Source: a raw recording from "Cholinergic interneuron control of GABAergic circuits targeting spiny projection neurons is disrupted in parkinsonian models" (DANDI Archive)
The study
The authors ask how striatal cholinergic interneurons, which release acetylcholine, influence GABAergic circuits targeting spiny projection neurons, in healthy mice and mouse models of Parkinson's disease.

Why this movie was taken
It is one of many repeated trials collected to compare electrically evoked acetylcholine release in control and model mice. This is a control (male C57BL/6, mouse 2, slice 2, field 3, trial 2): a live 280 µm sagittal slice, two-photon imaging of striatum at 920 nm. GRAB-ACh3.0 is a membrane sensor that brightens on binding extracellular acetylcholine. Left: fluorescence, fixed contrast set for this movie. Right: dF/F against the 3 s before the pulse, -20% (black) to +150% (white), same scale in all clips. The disc is 50 µm across (0.13 µm per displayed pixel); corners and central dot are unscanned. 144 frames, 0 to 7.347 s, about 51 ms apart. A single electrical pulse is logged at 4.95 s, from a bipolar electrode outside the field. Both panels are spatially smoothed and smoothed over 3 frames, blurring onset timing; fine flicker is photon noise. No motion or bleaching correction; orientation may be rotated or mirrored. The clip ends about 2.4 s after the pulse. The trial was not selected for what it shows. No drug is named in the caption.

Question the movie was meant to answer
Does the acetylcholine sensor signal in this field change around a single electrical pulse, and if so when, where and for how long?

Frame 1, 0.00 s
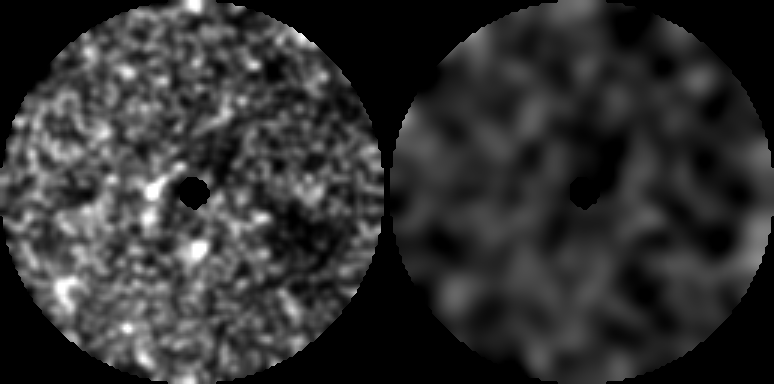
Striatal neuropil is resting here, with nearly five seconds to go before the pulse. Cholinergic interneurons are only a few percent of striatal neurons, but each spreads a dense, branching axon through the tissue. Many fire spontaneously in slices, and acetylcholinesterase quickly breaks down what they release. The transmitter reaches muscarinic receptors on spiny projection neurons and terminals, and nicotinic receptors on some GABAergic interneurons and on dopamine axons, which is how it can steer inhibition of projection neurons.

GRAB-ACh3.0 sits in the plasma membrane and reports extracellular acetylcholine, whichever axon released it. Its mottled fluorescence across the disc fits fine processes packed together. The darker patch about two-thirds of the way from the centre to the rim, roughly 10 by 12 µm, is probably a cell body whose interior lacks membrane sensor; the few bright spots could be sensor-rich membrane or autofluorescent deposits.

The dF/F map averages about 8% above its reference, with scattered patches but no coherent release site. So even an offset across the field need not mean released acetylcholine: the sensor may simply not yet have bleached to the level of the later reference period. Because dF/F is relative, steady ambient acetylcholine would be hidden in the baseline. The single pulse should depolarise cholinergic axons directly, testing how much they release and how quickly it is cleared.

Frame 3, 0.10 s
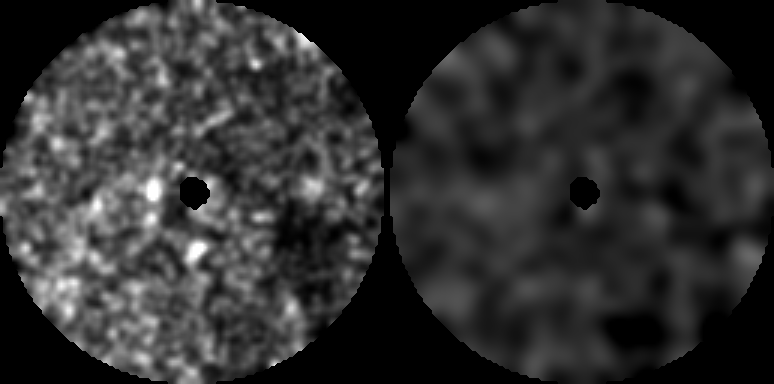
Striatal acetylcholine shows no detectable change over this tenth of a second. Patches of GRAB-ACh3.0 dF/F come and go between neighbouring frames without spreading or brightening together, as photon noise would, and the field average stays at about 7 to 8% above the reference. The map looks more even than at the start, probably because the smoothing had fewer frames to average there, so this is not evidence of falling acetylcholine. Spontaneous release from a few varicosities could still be hidden in this flicker.

The sensor-bearing membrane is more stable: the brightest spots near the centre persist, so they are real structures, though their brightness alone cannot separate dense sensor from autofluorescence. The dim, roughly 10 µm area also persists. Its size fits a spiny projection neuron soma, although a vessel or a patch of weak expression is possible.

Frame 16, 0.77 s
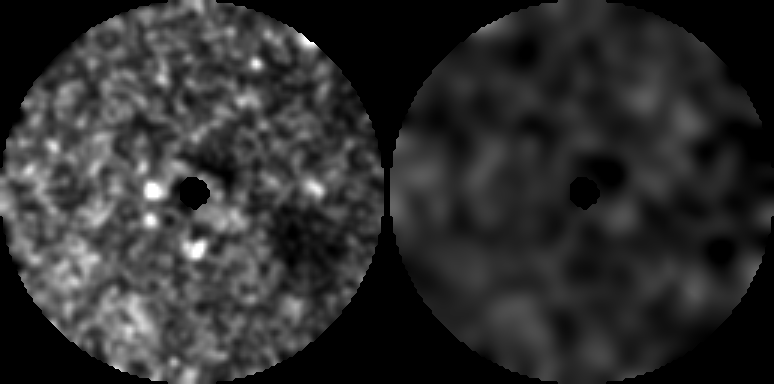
Striatal acetylcholine shows no release across these two-thirds of a second, although GRAB-ACh3.0 fluorescence sinks slowly over the whole field, from about 8% to 5% above the reference. A gradual fall shared by dim and bright tissue, with no pulse or local focus, is probably bleaching or settling of the fluorophore as scanning begins. In other slice imaging with this sensor, the first second of light is set aside for photobleaching [PMC13449880]. A real decline in ambient acetylcholine cannot be excluded from one trace.

Cholinergic interneurons in other slice recordings often fire at a few spikes per second, so some axons here have probably fired. Asynchronous spikes at scattered varicosities, with rapid cleavage by acetylcholinesterase, would produce small, local signals that could sit below this noise. A synchronous release should instead lift the field together and last several frames, whereas the patches here change position from one sampled frame to the next.

The dark dF/F spots next to the centre and near the presumed soma lie over dim, sensor-poor membrane, where dF/F is noisier, so they are no evidence of local acetylcholine loss. The bright structures hold their positions.

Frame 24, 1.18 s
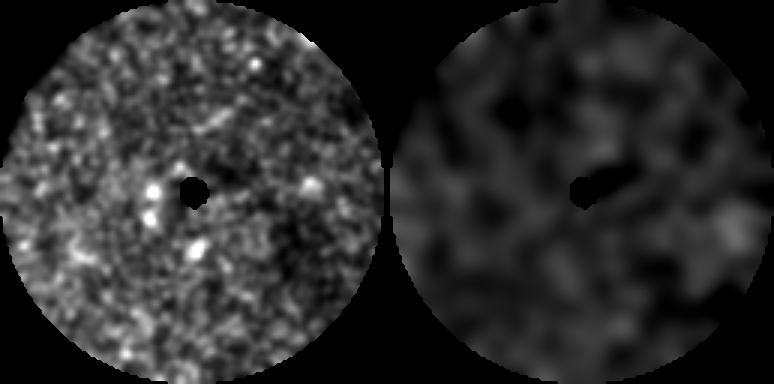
Striatal acetylcholine shows no release building across the neuropil, and the slow fall of GRAB-ACh3.0 fluorescence continues, from about 4% to 2% above the reference, as continuing bleaching would produce. A patch near the rim, beside the presumed soma, is brighter at the end. Release from a local axon could do this, but the patch is no larger than the flicker elsewhere, and smoothing makes neighbouring frames share the same noise. Only persistence would argue for transmitter.

A dark dF/F spot next to the centre recurs through much of this interval, changing shape. It overlies dim, sensor-poor tissue, where a small fluorescence difference becomes a large fractional one. Its baseline also comes from about 1.95 to 4.95 s, so the spot means dimmer than that later period, not a loss from an earlier level. Noise over dim membrane is the likeliest cause: the tissue shows no measurable shift, and diffusion should blur a few-micrometre pocket of low acetylcholine.

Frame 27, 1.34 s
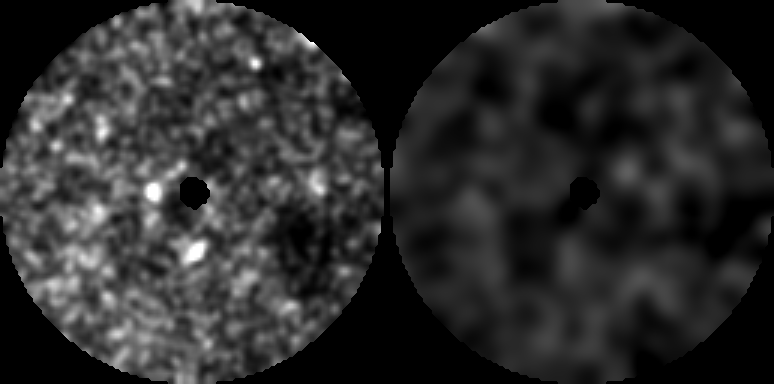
Striatal acetylcholine is still at rest, and the one candidate for spontaneous release has failed its test. The GRAB-ACh3.0 patch near the rim, beside the presumed soma, weakens by 1.23 s, is gone by 1.28 s and is replaced by low dF/F by 1.34 s. Bound sensor would probably fade more slowly and return toward baseline, so photon noise carried across frames by the smoothing explains it better than transmitter from a local axon.

The low-dF/F pocket next to the centre also disappears by 1.28 s, as noise over dim membrane would. The lower of the paired bright spots and a thin, process-like streak dim at about the same time, while the other bright spots stay put. The spot has dimmed and recovered by similar amounts since the start, so flicker explains this without movement or a change in acetylcholine.

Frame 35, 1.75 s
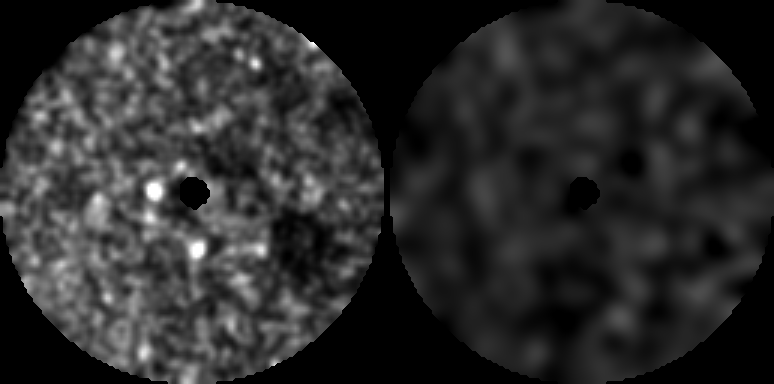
Striatal acetylcholine remains at its resting level, with no coordinated release across the neuropil. Two short-lived GRAB-ACh3.0 patches appear near the presumed soma. One lies beyond it toward the rim and is brightest at about 1.44 to 1.49 s. The stronger one sits at the rim just outside the soma, rises from 1.54 s, peaks near 50% dF/F at 1.64 s and is back at baseline by 1.75 s. A brief burst from a local axon could brighten such a spot. Still, the rise and fall take about as long as the smoothing would stretch one fluctuation, this tissue is dim and therefore noisy, and bound sensor would probably fade more slowly, so photon noise is more likely.

The presumed soma stays in place as a dim area, and the deepest dF/F dips near it shift between frames, as expected where little sensor is present. The lower of the paired bright spots recovers by 1.49 s and weakens again, so its earlier dimming is poor evidence for axial movement. The steadier bright structures again argue against sideways drift.

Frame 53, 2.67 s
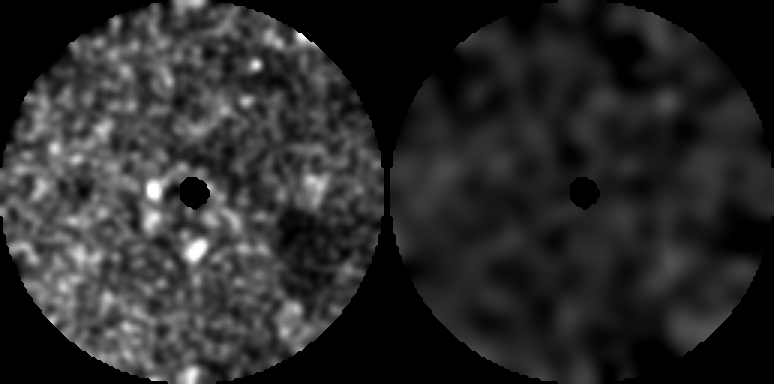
Striatal acetylcholine stays at rest, with no field-wide or lasting local rise over almost a second. Brief GRAB-ACh3.0 patches appear in several places. Two near the rim are the brightest, at about 2.11 to 2.16 s and 2.41 to 2.47 s; another is compact and lies between the centre and the rim, above the presumed soma, at 2.52 s. None lasts, and the compact one has gone by 2.67 s. A brief release from one varicosity could look like this, but similar patches keep appearing elsewhere without settling at one site, so photon noise is more likely.

From about 1.95 s the tissue is in its own dF/F reference period, so any steady acetylcholine maintained by tonic cholinergic firing is built into the zero level. Such firing remains plausible but unseen.

The presumed soma stays dim and the two brightest structures stay in place, although the lower one changes outline slightly. The field average has levelled off within about 2% of the reference after the slow fall of the first second and a half, so bleaching or drift should not much distort the coming comparison.

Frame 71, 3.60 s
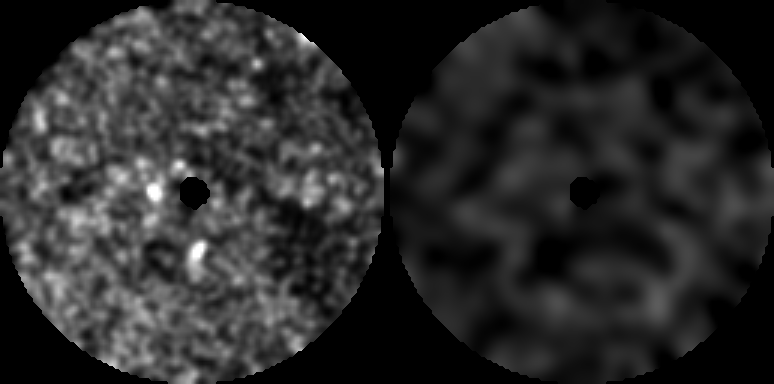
Striatal acetylcholine stays at its resting level, with no shared or lasting rise across the neuropil. The best candidate for spontaneous release is a faint GRAB-ACh3.0 patch roughly 9 µm from the centre, on the side toward the presumed soma but nearer the upper rim. Signal recurs around there at 2.83, 2.98 and 3.13 s, longer than the smoothing alone should stretch one fluctuation, so a few active varicosities are possible. However, its position and shape shift, and much of that area is below baseline at 3.29 s. Chance overlap of noise patches is therefore more likely than transmitter binding and slowly unbinding. A compact patch beside the centre at 3.44 s is absent at 3.29 and 3.60 s, so it is weaker evidence still.

The presumed soma is less sharply outlined at the end and the lower bright structure looks elongated, but both hold their places. Slight axial movement or noise could explain this; neither requires cellular change.

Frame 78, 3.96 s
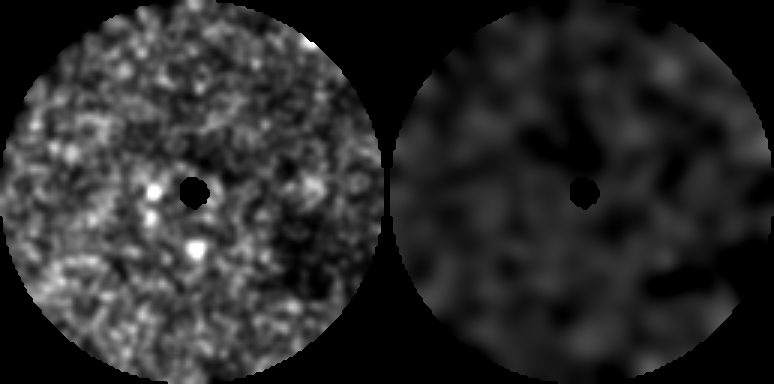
Striatal acetylcholine remains at rest, with no coordinated or lasting release about a second before the pulse. The brightest GRAB-ACh3.0 patch of this interval sits at the rim, just outside the presumed soma. It stands out at 3.65 s, peaks at about 3.70 s and is gone by 3.80 s. A local axon or a source just beyond the disc could have released a little transmitter. However, bound sensor would probably fade more slowly, and the signal is noisier at the edge, where smoothing has fewer neighbouring pixels to average, so noise is more likely.

The low-dF/F area that appears along the rimward side of the presumed soma at 3.90 to 3.96 s is weak evidence for falling acetylcholine, because it lies in dim, sensor-poor tissue and those frames share smoothed data.

The lower bright structure becomes compact again without leaving its place, so its earlier elongation was probably noise or slight axial movement.

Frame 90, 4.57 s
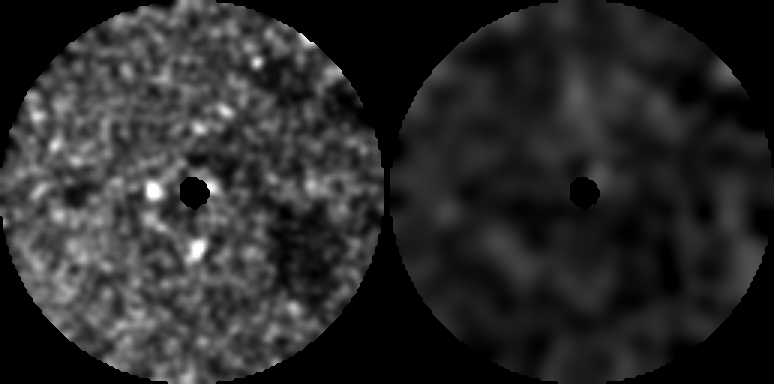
Striatal acetylcholine is still at rest about 0.4 s before the pulse, with no shared or lasting rise and no sign that release is building. The most organised GRAB-ACh3.0 signal is a faint streak at 4.06 s, running from beside the centre toward the rim past the presumed soma. Varicosities along one axon could make such a shape, but the streak is not evident at 3.96 s and has broken up by 4.16 s, faster than bound sensor would probably fade, so chance alignment of noise patches is more likely.

Low dF/F next to the centre appears at 3.96 to 4.06 s, is gone by 4.37 s and returns in a different shape at 4.47 s. Because this happens within the reference period and over dim membrane, it favours noise over a pocket of low acetylcholine.

The smaller of the paired bright spots fades by 4.57 s, as it has before, while its neighbour and the other bright structure hold their places. The tissue therefore enters the pulse without obvious sideways drift.

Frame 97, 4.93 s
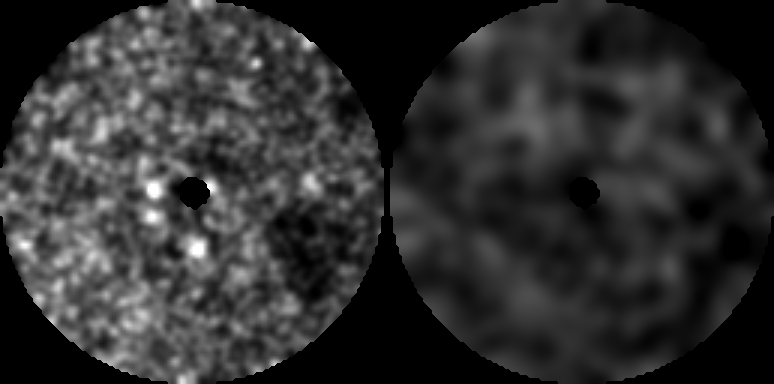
Striatal acetylcholine stays at rest through 4.88 s, then begins to rise. At 4.93 s GRAB-ACh3.0 dF/F lifts to about 7% averaged over the field, more than five times the standard deviation of the pre-pulse average. Single patches still look like flicker, but the shared lift does not. It is strongest in the half of the field that includes a patch about 10 µm from the centre, on the side away from the presumed soma, and the neuropil above the soma.

The frame is labelled just before the 4.95 s pulse, but the three-frame smoothing mixes in the following frame, and the pulse may fall within this frame's own scan. The lift is therefore almost certainly the first trace of evoked release rather than spontaneous release ahead of the pulse. Many cholinergic axons firing together would raise acetylcholine at many varicosities at once, giving such a diffuse pattern.

The smaller paired bright spot is visible again in its old place, so its fading was not lasting loss or sideways drift.

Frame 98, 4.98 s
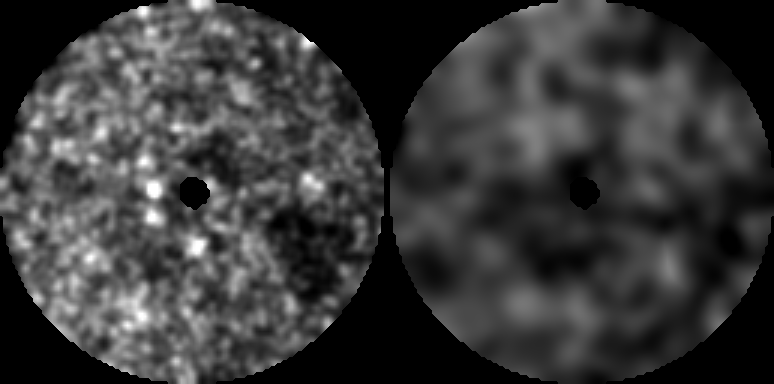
Striatal acetylcholine is now clearly rising in response to the pulse. GRAB-ACh3.0 dF/F reaches about 19% averaged over the field, up from 7% one frame earlier and roughly fifteen times the standard deviation of the pre-pulse average. Several patches faint at 4.93 s have brightened in nearly the same places, including those above the presumed soma and about 10 µm from the centre on the opposite side, though the two frames share smoothed data.

The pulse probably fires many cholinergic axons directly; calcium entry at their varicosities then triggers vesicle release within milliseconds. Recruitment through other neurons could add to this, but these frames cannot separate the two.

The rise is uneven: about 25% in the upper half of the field against 13% in the lower, with tissue just below the centre and parts of the soma region staying low. Different densities of active varicosities, the amount of sensor and unresponsive background fluorescence could all contribute, and noise shapes the finest patches, so they are not yet a map of release sites.

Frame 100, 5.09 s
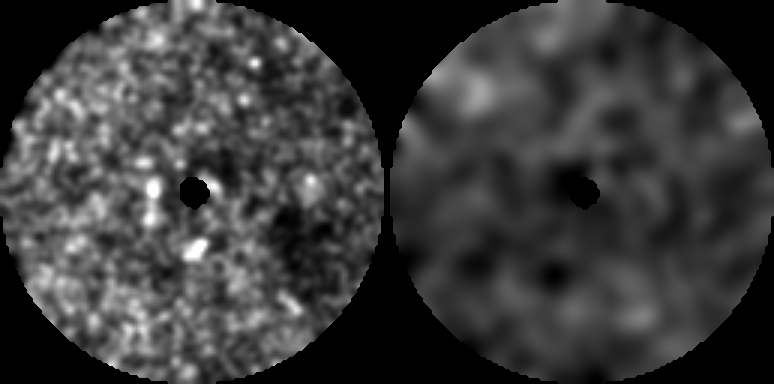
Striatal acetylcholine signal reaches its peak about 0.1 s after the pulse and starts to decline. GRAB-ACh3.0 dF/F averages about 23% over the field at 5.04 s, then 19% at 5.09 s. That last frame shares no smoothed data with 4.93 s, so the response is not one frame's noise. A single volley of vesicle release should end within milliseconds; acetylcholinesterase and diffusion then clear the transmitter, while sensor unbinding delays the fall of the signal.

The patch about 10 µm from the centre, opposite the soma, is bright at 5.04 s but back near the field average by 5.09 s, so noise probably shapes part of it. A patch farther out on that side, about 19 µm from the centre, behaves differently: it climbs steadily to nearly 90% dF/F at 5.09 s, far beyond pre-pulse fluctuations at that spot. Denser or more strongly recruited varicosities there are a good explanation, although locally responsive sensor cannot be excluded. Low dF/F beside the centre overlies dim membrane, so it need not mean missing release.

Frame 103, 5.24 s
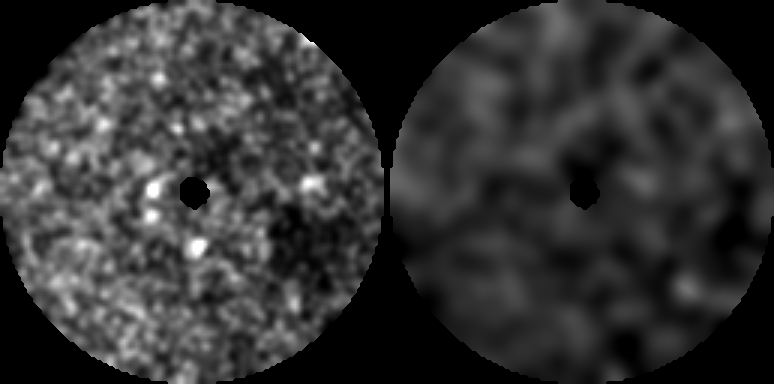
Striatal acetylcholine signal is falling by 0.2 to 0.3 s after the pulse but is still clearly raised. GRAB-ACh3.0 dF/F averages 15% at 5.14 s and 11% at 5.24 s, about half its peak. With no sign of renewed release, acetylcholinesterase and diffusion are probably removing transmitter, and sensor unbinding means free acetylcholine may have fallen sooner. In other striatal slices, inhibiting the esterase lengthens the single-pulse GRAB-ACh3.0 transient without significantly changing its peak [PMC13449880], so hydrolysis probably shapes this decline.

The upper half of the field still averages about 16% at 5.24 s and the lower half 6%, continuing a rise that was larger above from the start. Broad bright and dim areas also keep their places between 4.98 and 5.19 s, frames that share no smoothed data, which pre-pulse patches do not do. Part of the unevenness is therefore local to the tissue, in varicosity density, recruitment or sensor.

The patch near the rim opposite the soma fades in place, to about 40% at 5.24 s, as local release would. A small patch at the edge of the presumed soma persists from 5.14 to 5.24 s, but it borders sensor-poor tissue, so noise could explain it. The bright structures keep their places, making sideways drift an unlikely cause of the decline.

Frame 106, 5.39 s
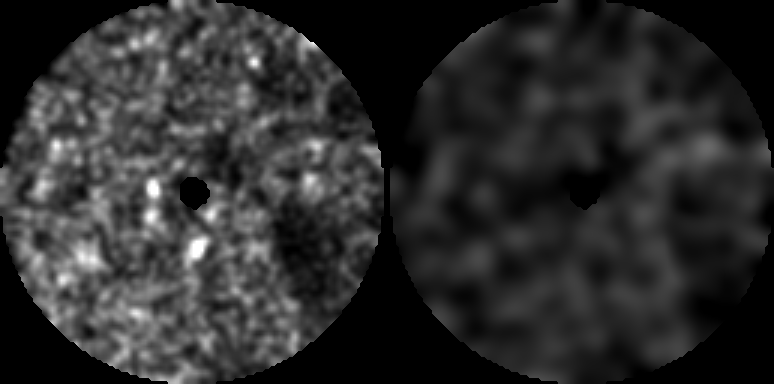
Striatal acetylcholine signal is still falling about 0.4 s after the pulse and has nearly reached its resting level. GRAB-ACh3.0 dF/F averages 8% over the field at 5.29 s, 5% at 5.34 s and 4% at 5.39 s. By then single patches look like pre-pulse flicker, but the average is still above the last pre-pulse second, so a small residue of bound sensor remains. One volley, then hydrolysis by acetylcholinesterase, diffusion and sensor unbinding, would explain a decline with a time constant near 0.3 s.

The upper half of the field loses its excess over the lower half by 5.39 s. Because it had risen higher at the peak, this difference fits a larger local response better than slower local clearance. The spot near the rim opposite the soma fades to about 10% by 5.34 s and merges with its surroundings.

The patch at the edge of the presumed soma persists at 5.29 s, weakens by 5.34 s and is gone by 5.39 s. Local release could fade this way, but so could noise stretched by smoothing. A faint arc of neuropil beside the soma appears at 5.34 to 5.39 s, around a darker interior; lingering transmitter is possible, but those two frames share data, so it needs to persist.

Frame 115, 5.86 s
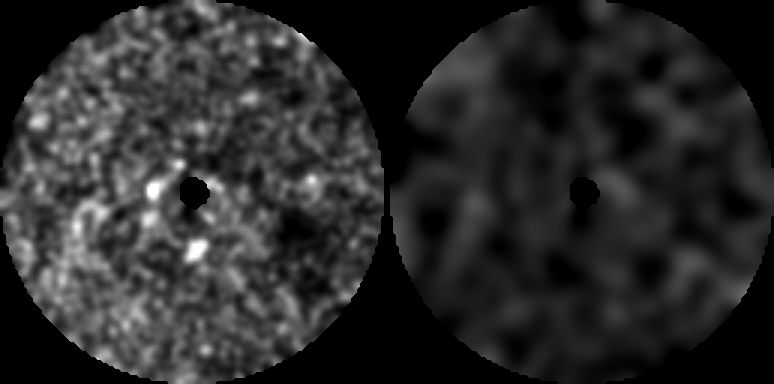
Striatal acetylcholine signal makes the last part of its return to rest from about 0.5 to 0.9 s after the pulse, with no second wave of release. GRAB-ACh3.0 dF/F averages 3 to 4% at 5.45 to 5.50 s, stays near 2.5% through 5.75 s and is close to zero at 5.86 s. The tail is too faint to see in any one patch and is not far above baseline wander, but it continues the evoked decline. Slowly unbinding sensor or the last transmitter being hydrolysed could produce it.

The arc beside the presumed soma breaks up at 5.45 s and is gone by 5.55 s, so lingering transmitter there is now unlikely. A small patch at the edge of the unscanned centre lasts longer, from 5.70 to 5.86 s. Those end frames share no smoothed data, so a few active varicosities are possible, but the patch shifts and borders dim membrane, where noise is amplified.

Scattered low-dF/F spots deepen by 5.86 s, especially between the centre and the upper rim. Spontaneous cholinergic firing could pause after a pulse and lower ambient acetylcholine, but spots this patchy do not show that.

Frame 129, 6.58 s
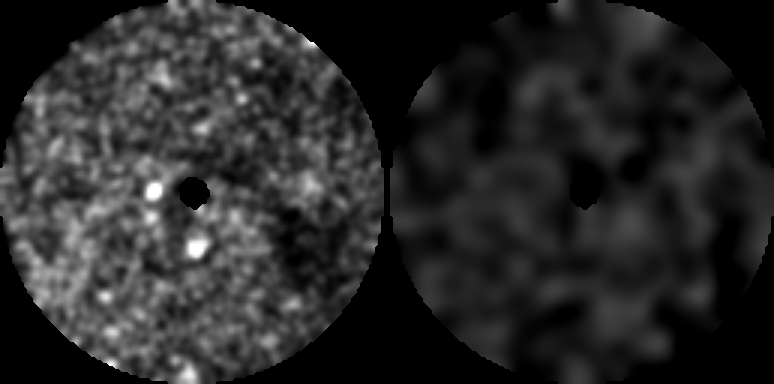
Striatal acetylcholine stays near its resting level from about 0.9 to 1.6 s after the pulse, with no second release wave and no clear undershoot. GRAB-ACh3.0 dF/F looks slightly lower across much of the neuropil at 6.11 s but recovers by 6.22 s. The low spots noted at 5.86 s do not hold their places, so a lasting fall in ambient acetylcholine from a cholinergic firing pause is not supported, although a small one could hide in the noise.

The patch at the edge of the unscanned centre becomes an arc by 5.96 s and is gone by 6.11 s. A different faint signal recurs between the centre and the presumed soma from 6.22 to 6.58 s, longer than the smoothing alone would stretch one fluctuation. A few spontaneously active varicosities could produce it, but its shape keeps changing and it is no stronger than patches elsewhere, so overlapping noise is more likely.

The bright structures stay in place, so sideways drift is not hiding a response.

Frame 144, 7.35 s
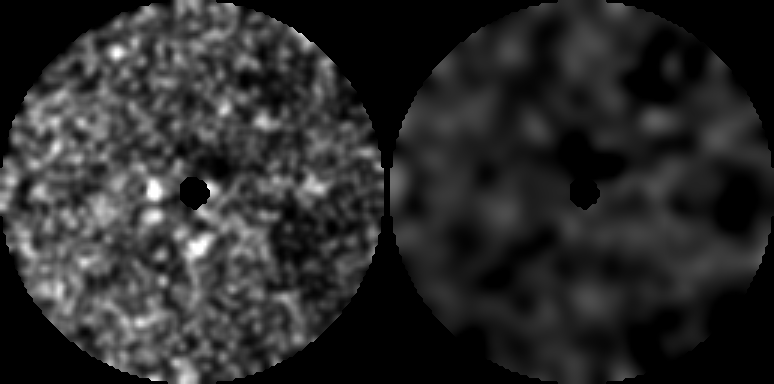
Striatal acetylcholine stays near its resting level from about 1.6 to 2.4 s after the pulse, with no late release wave. GRAB-ACh3.0 dF/F averages about 2% below the reference, with a brief low near 3% at 6.88 s. Continued slow bleaching would do this, so it is not evidence that a pause in cholinergic firing lowered acetylcholine.

A patch at the rim just outside the presumed soma builds from 6.83 s, is strongest at about 6.94 s and has faded by 7.09 s. Local spontaneous release is possible, and brief patches have appeared near there before. But they shift in position, and dF/F is noisy in this dim tissue, so noise is more likely.

The stronger contrasts at 7.35 s, including low dF/F beside the centre and a less compact lower bright structure, probably reflect fewer frames being averaged at the clip's end.

Overall, this field shows a clear, field-wide rise evoked by the pulse. It peaked near 23% dF/F about 0.1 s after the pulse, halved in the next 0.2 s and faded into the baseline by about 0.9 s. One volley of cholinergic release followed by rapid clearance is the likeliest explanation. The rise was stronger in some tissue than elsewhere, but one trial cannot show whether those places are fixed release sites.

